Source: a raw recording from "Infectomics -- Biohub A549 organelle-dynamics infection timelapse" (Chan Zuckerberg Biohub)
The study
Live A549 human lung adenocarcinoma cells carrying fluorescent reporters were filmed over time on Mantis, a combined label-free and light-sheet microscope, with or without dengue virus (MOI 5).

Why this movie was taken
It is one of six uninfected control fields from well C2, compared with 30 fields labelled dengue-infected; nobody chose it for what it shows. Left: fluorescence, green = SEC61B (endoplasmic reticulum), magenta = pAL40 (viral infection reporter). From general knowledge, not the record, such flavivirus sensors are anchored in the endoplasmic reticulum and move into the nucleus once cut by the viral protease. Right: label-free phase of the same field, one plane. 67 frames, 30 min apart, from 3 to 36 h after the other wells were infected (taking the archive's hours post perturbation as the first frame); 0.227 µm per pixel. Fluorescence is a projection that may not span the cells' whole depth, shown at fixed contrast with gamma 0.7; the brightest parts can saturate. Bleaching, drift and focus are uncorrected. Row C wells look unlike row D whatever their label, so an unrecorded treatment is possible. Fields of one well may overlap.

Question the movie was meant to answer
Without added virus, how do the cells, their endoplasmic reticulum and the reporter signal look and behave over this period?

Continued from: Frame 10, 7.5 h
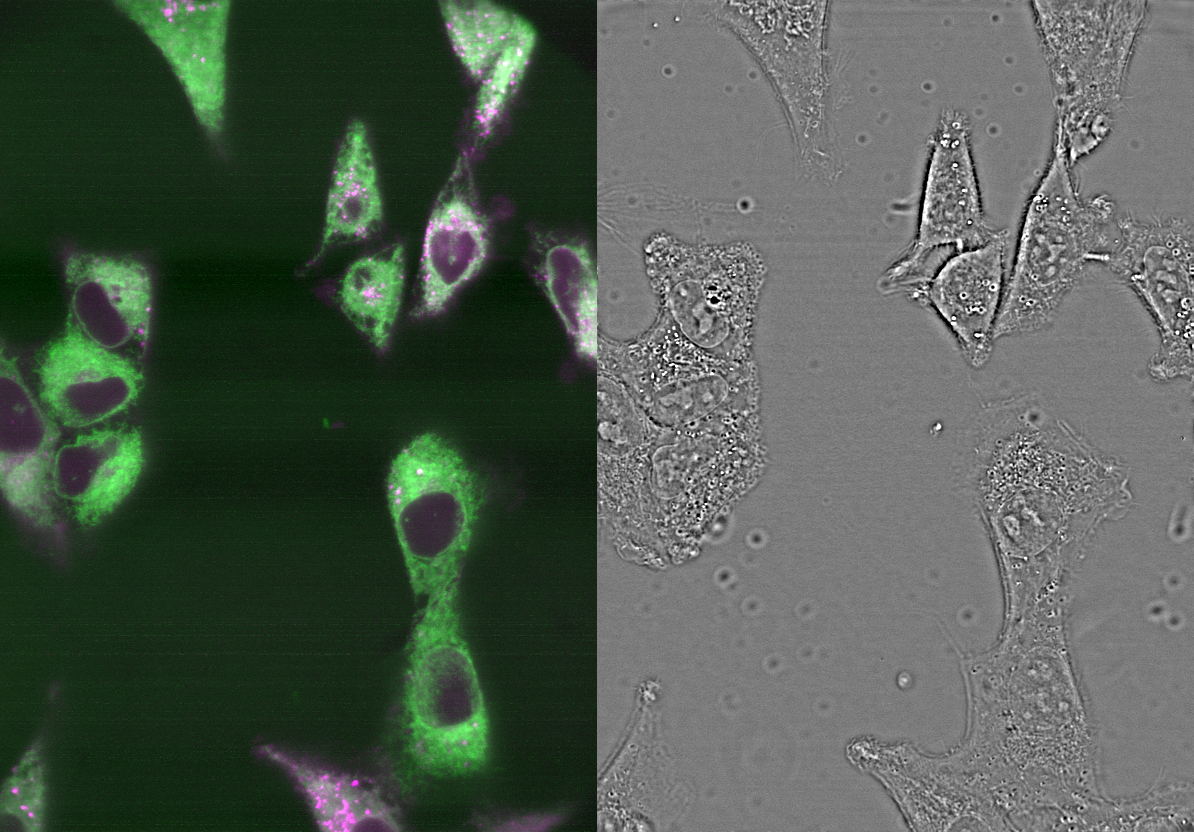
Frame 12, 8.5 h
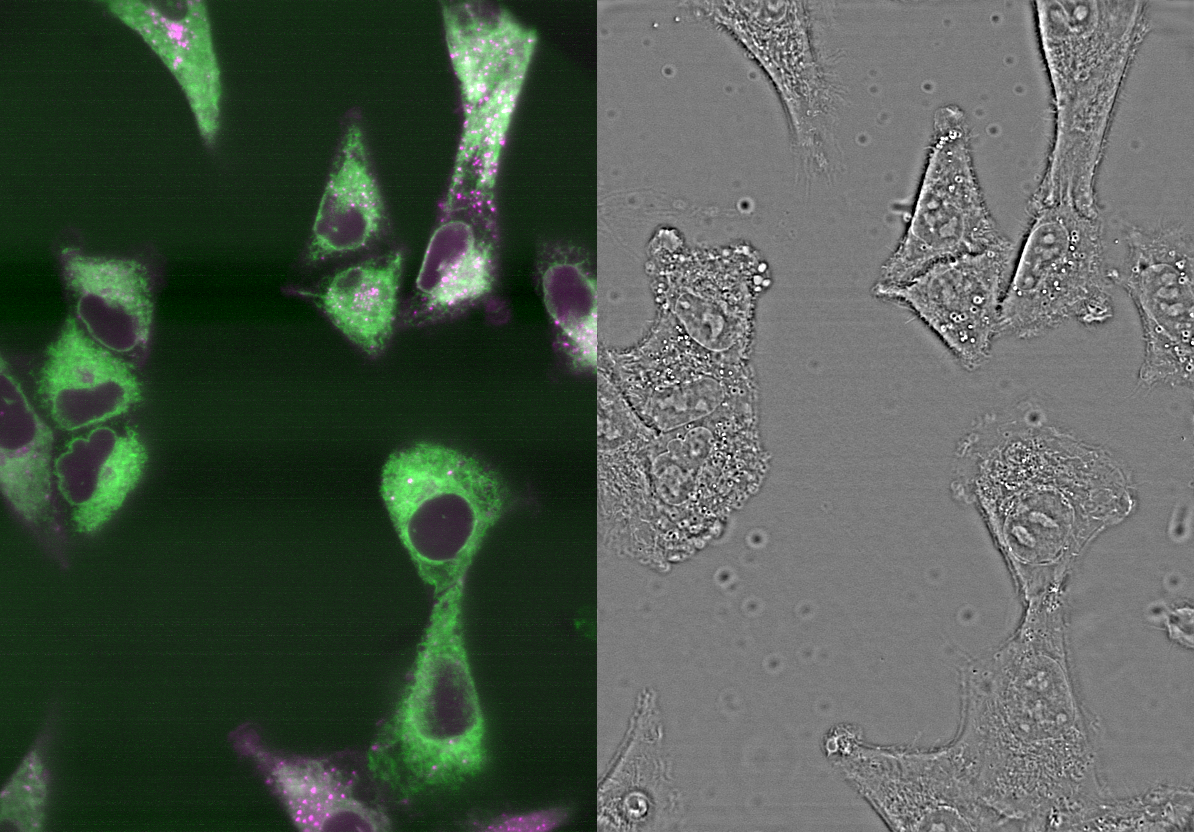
The newest daughters are rebuilding interphase nuclei. The upper one's nucleus has enlarged from a small, irregular ring into a broad, mostly clear compartment, with most expansion in the first half hour, probably as nuclear import and added envelope membrane swell it while chromatin decondenses. Its sister's still looks small in SEC61B, perhaps because reticulum overlies it. Both bodies have broadened and now abut.

The right neighbour's daughters lost their phase-bright strand between 7.5 and 8.0 h. If it was the bridge, abscission came roughly 1–2 h after cleavage, though the strand could have moved out of focus. The left daughter's nucleus is now a smoother oval, with reticulum and pAL40 puncta massed on one side; its haze has not clearly risen further. The cell above has extended a broad process to it, carrying pAL40 puncta into a reticulum-poor end.

The lowest nucleus in the left group, apparently a first daughter, is newly scalloped, so envelope shape can fluctuate hours after mitosis. No nucleus shows clear sensor accumulation.

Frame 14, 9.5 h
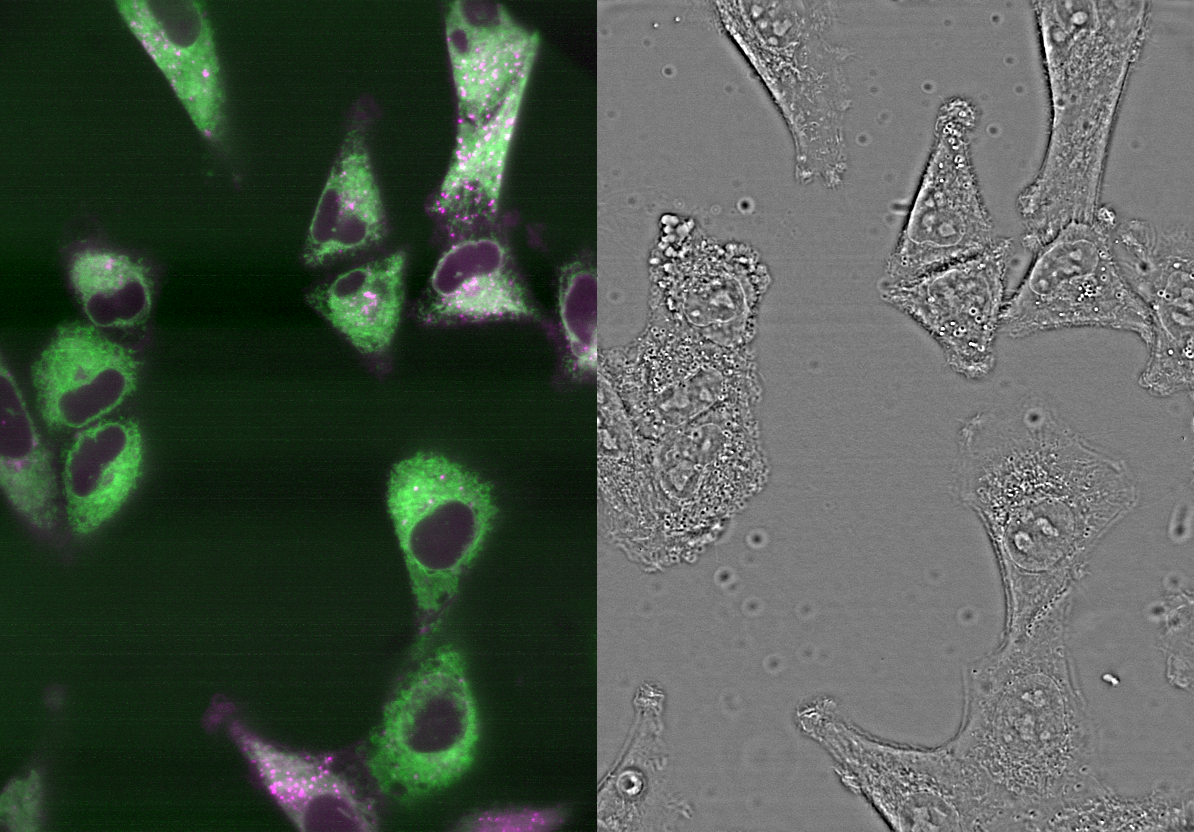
The newest daughters are polarising away from each other. Each now has a reticulum-poor ruffle at the end opposite its sister, with pAL40 puncta between nucleus and ruffle, perhaps around a Golgi or centrosome still on the former spindle-pole side. The upper nucleus has become deeply lobed rather than simply rounding up; the lower one still shows only a small clear opening.

The older left daughter of the right neighbour has broadened its base toward its sister, and the two meet again along a concave edge in phase. Its nucleus has turned and widened across the cell, probably following the cytoskeleton's new axis, and its haze has not clearly risen.

In the lower pair, reticulum has again withdrawn from the waist, leaving pAL40 puncta, though phase shows cytoplasm still spread there; reticulum extent therefore changes independently of cell outline. The scalloped left-group nucleus has smoothed, while the one at the group's top has become notched, supporting fluctuating envelope shape. That top cell has also begun to bleb along its free edge, probably as its cortex contracts. No nucleus shows clear sensor accumulation.

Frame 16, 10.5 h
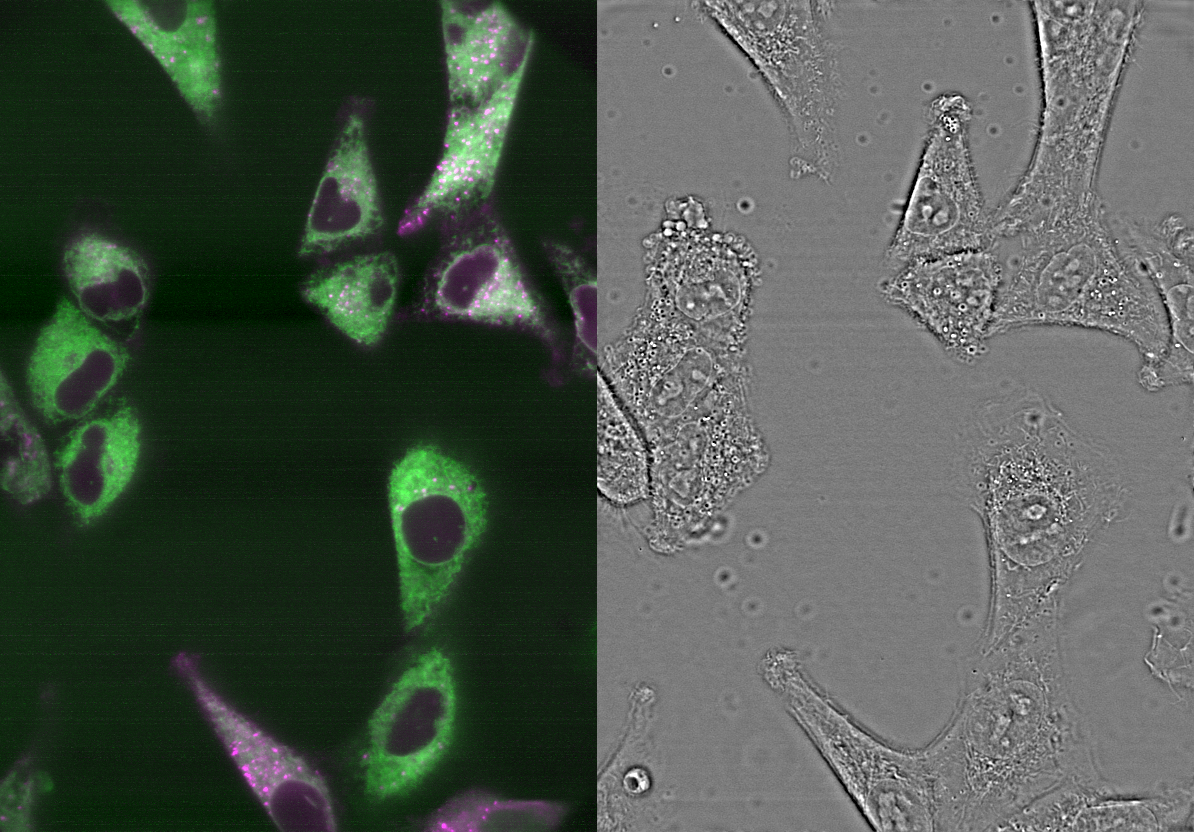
The cell at the left edge of the left group has probably entered mitosis. At 10.0 h it was spread around a large, rimmed nucleus; at 10.5 h its body is thick and refractile with retraction fibres, and SEC61B has lost the rim and lies in patches among pAL40 clusters. Much of it is out of view, so simple contraction is possible.

The newest daughters are no longer polarising symmetrically: the lower one has lost its ruffle and become compact, while the upper keeps a faint reticulum-poor tip. pAL40 puncta have spread out in the lower daughter, which weakens a lasting link to its former spindle pole. Its nucleus showed two clear openings at 10.0 h and now mainly one at the side, probably because it is lobed and partly covered by reticulum.

The cell above has drawn its broad process into a narrow tip packed with pAL40 puncta, with reticulum filling in behind. The lower-left elongated cell has advanced steadily, its nucleus following, so its organelles are redistributed with the cell axis. The topmost left-group nucleus briefly looked split before its lobes rejoined, so deep folding is likelier than fragmentation. No visible nucleus shows clear sensor accumulation.

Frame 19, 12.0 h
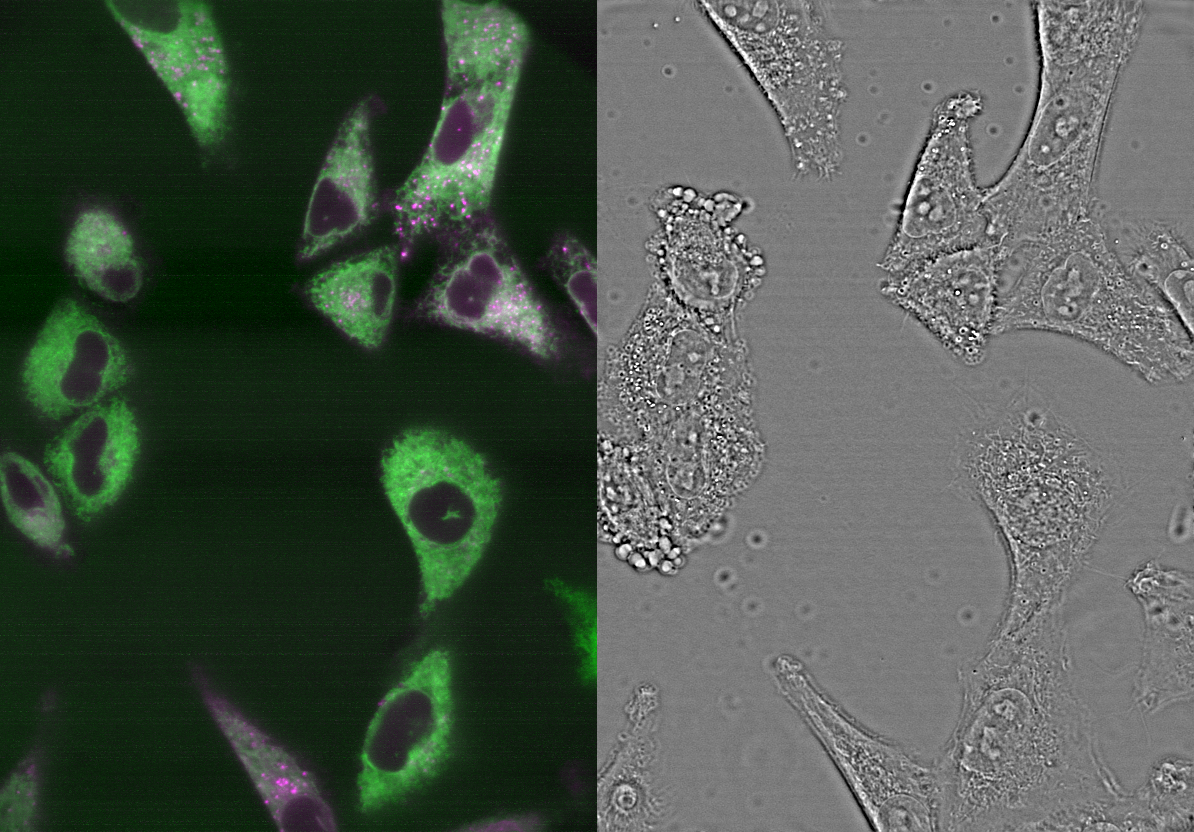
The left-edge cell has rebuilt a nucleus, so it probably divided, with its sister out of view. It was refractile and had no rimmed nucleus at 11.0 h; by 11.5 h a smaller body held a rimmed nucleus and large phase-bright blebs, as if its cortex were still contracting on exit from mitosis. The left group's top cell still carries the blebs it has had since about 9 h. Its SEC61B-clear opening has shrunk while phase shows a large nucleus, so overlying reticulum probably hides part of it and apoptosis is not evident.

The cell above the right neighbour's daughters is turning its narrow tip into a broad, exploratory front. Its nucleus has moved forward, while pAL40 puncta once packed at the tip have fanned out over a reticulum-poor margin, as microtubule transport into a widening lamella would produce. In the newest lower daughter the puncta have regathered beside the nucleus, so their dispersal was reversible.

A branched SEC61B strand has appeared in the upper nucleus of the lower pair, probably an envelope invagination; its premitotic meaning is uncertain. The older left daughter's nucleus has become bilobed. Neither change brings clear sensor accumulation.

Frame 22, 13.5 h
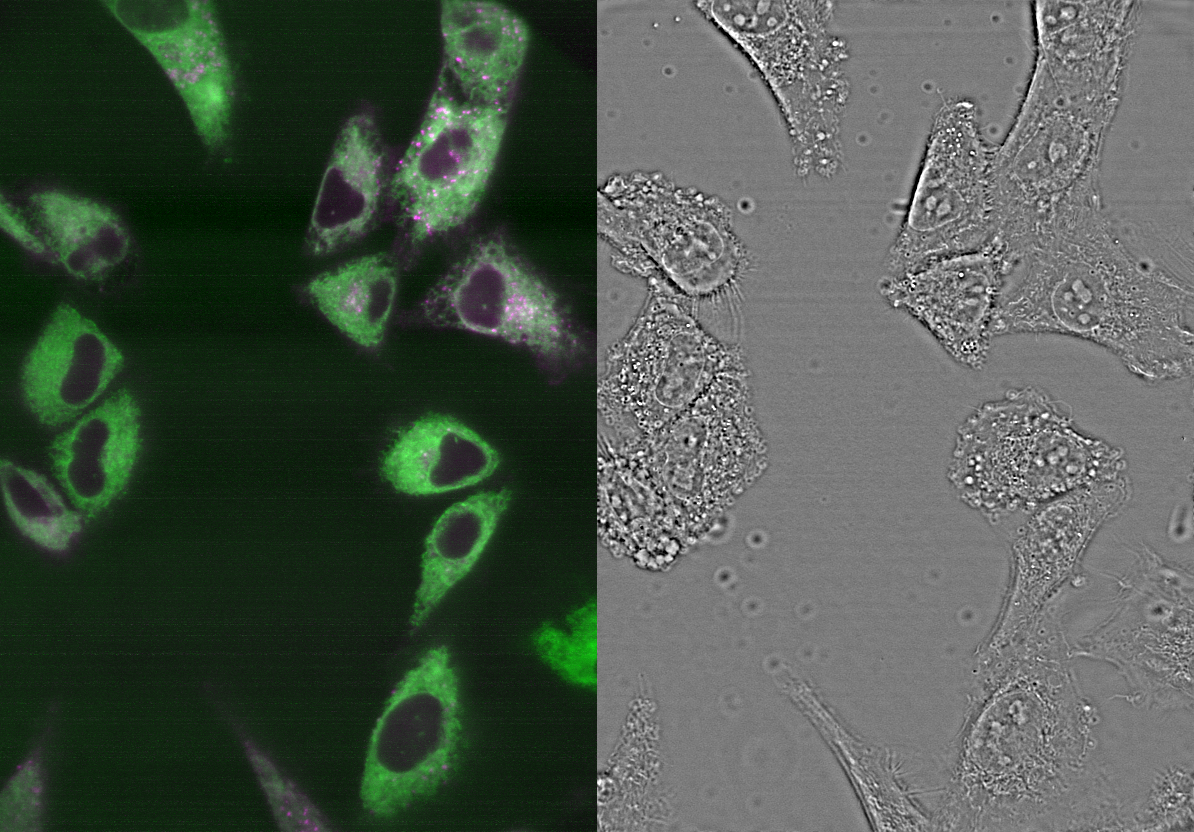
The upper cell of the lower pair has divided, the fourth division filmed in full view. Its nucleus was intact at 12.0 h, yet by 12.5 h phase showed two dark bars, probably segregated chromosomes, near the ends of a furrowed cell, so envelope breakdown through anaphase took under 30 minutes. SEC61B strands ran lengthwise between the poles, suggesting membrane aligned along the elongating spindle. By 13.0 h both daughters had large, rimmed nuclei; the upper blebbed heavily as it respread and still keeps blebs at its margin, so its cortex has only partly relaxed, while the lower is smooth.

The branched strand at 12.0 h therefore preceded mitosis by under 30 minutes. A premitotic invagination is plausible, but other nuclei fold without dividing.

The left group's top cell has lost most of its blebs and keeps its nucleus, supporting reversible contractility rather than apoptosis; retraction fibres trail from its lower edge. The cell above the right neighbour's daughters has drawn its exploratory front back, its pAL40 puncta now nearer the nucleus. Overlying puncta make that nucleus look hazier, without clear sensor accumulation.

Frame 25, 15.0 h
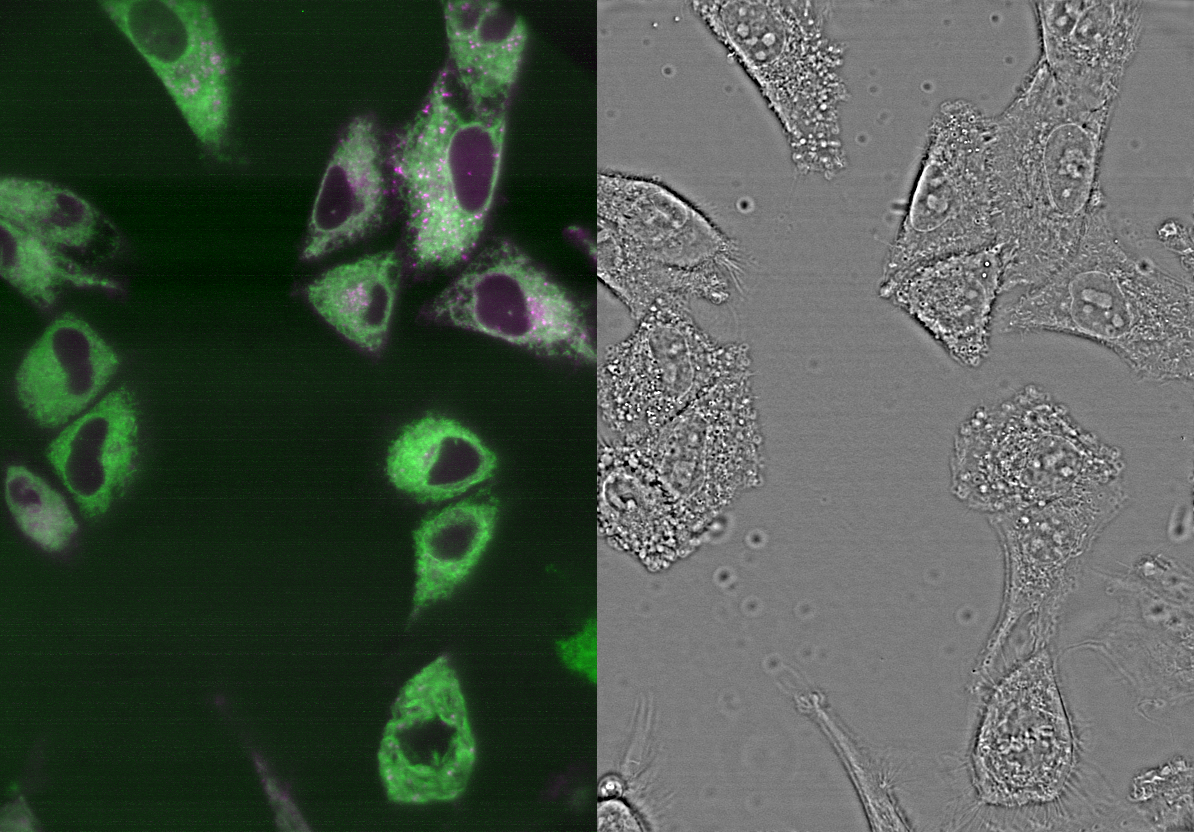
The lowest cell has entered mitosis. Its nucleus was a smooth, rimmed oval at 14.5 h. By 15.0 h the envelope rim is gone, SEC61B lies in thick layers and strands around an irregular clearing, and phase shows retraction fibres around a contracted body with dark central material, probably chromosomes in prometaphase. Envelope breakdown therefore took under 30 minutes. Apart from a brief SEC61B patch over the nucleus at 13.0 h, no strand came first, so that feature is not a consistent premitotic sign. If this is the sister of the cell that divided around 12.5 h, their cycles differ by about 2.5 h. At the bottom-left edge a spread cell has also drawn in to a refractile body trailing fibres, perhaps rounding for mitosis mostly out of view.

The cell above the right neighbour's daughters has shifted its nucleus to one side. Reticulum and pAL40 puncta covered much of it at 14.0 h, then occupied the opposite side. The uncovered nucleus still has an even haze, so overlying puncta were not its whole cause; it may reflect higher expression, and it remains dimmer than the cytoplasm.

The left group's top cell has respread with a smooth margin, further supporting reversible blebbing.

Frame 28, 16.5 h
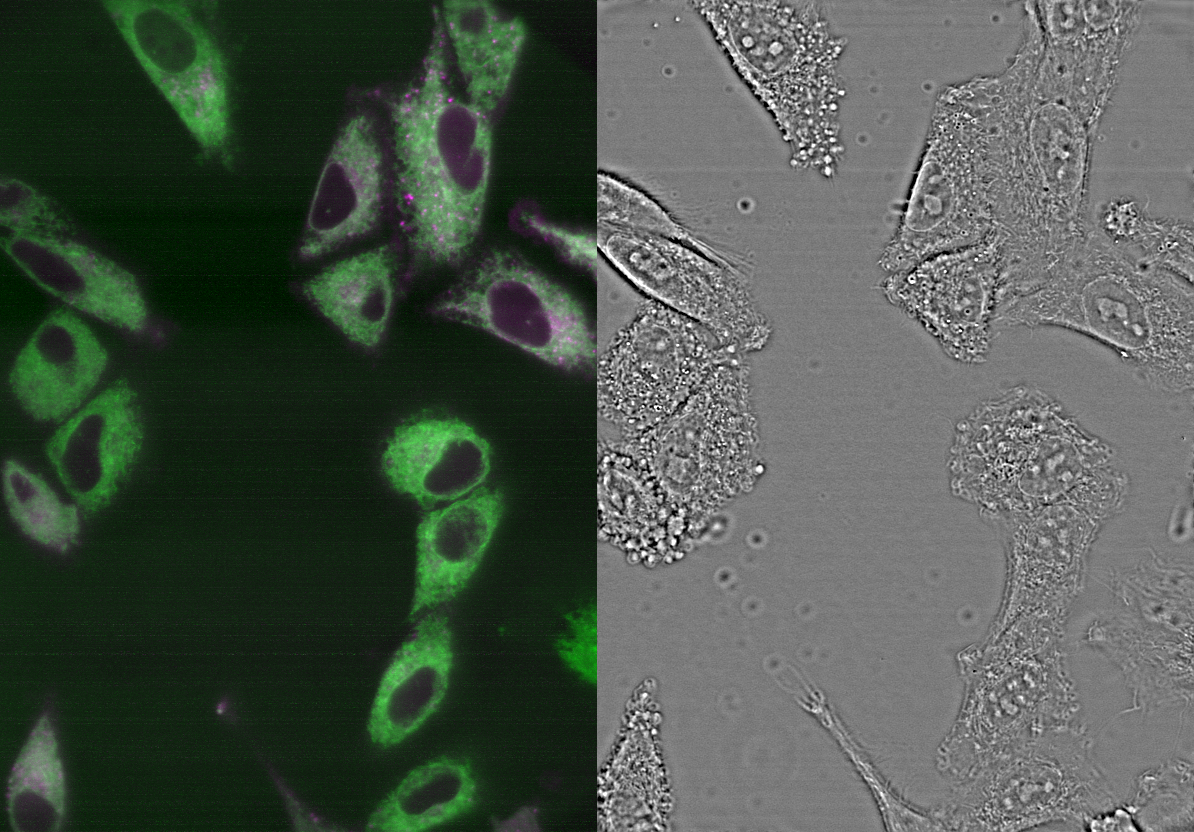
The lowest cell has completed the fifth division filmed in full view. From apparent prometaphase at 15.0 h, it had become two contracted bodies by 15.5 h. A narrow SEC61B-free bar lay across the upper one, probably still-compact telophase chromatin being enclosed by reticulum; the lower was refractile, with a side bleb that reticulum had entered. By 16.0 h both daughters had flattened around broad oval nuclei with SEC61B rims, so nuclear expansion and respreading took under 30 minutes and then slowed. Both nuclei remain dim, again without visible sensor carry-over. The bottom-left cell has re-extended around a rimmed nucleus with blebs at its margin, so it too probably divided, partly out of view.

A cell entering from the left edge has migrated inward while the left group's top cell retreats past it. Its narrow process has been replaced by a broad body filled with reticulum, its nucleus has followed, and a reticulum-poor, pAL40-marked ruffle leads.

The first daughter below it showed a bilobed nucleus crossed by a thin SEC61B line at 15.5 h, then only one clear lobe. Reticulum probably covers the other, though lobe retraction is possible.

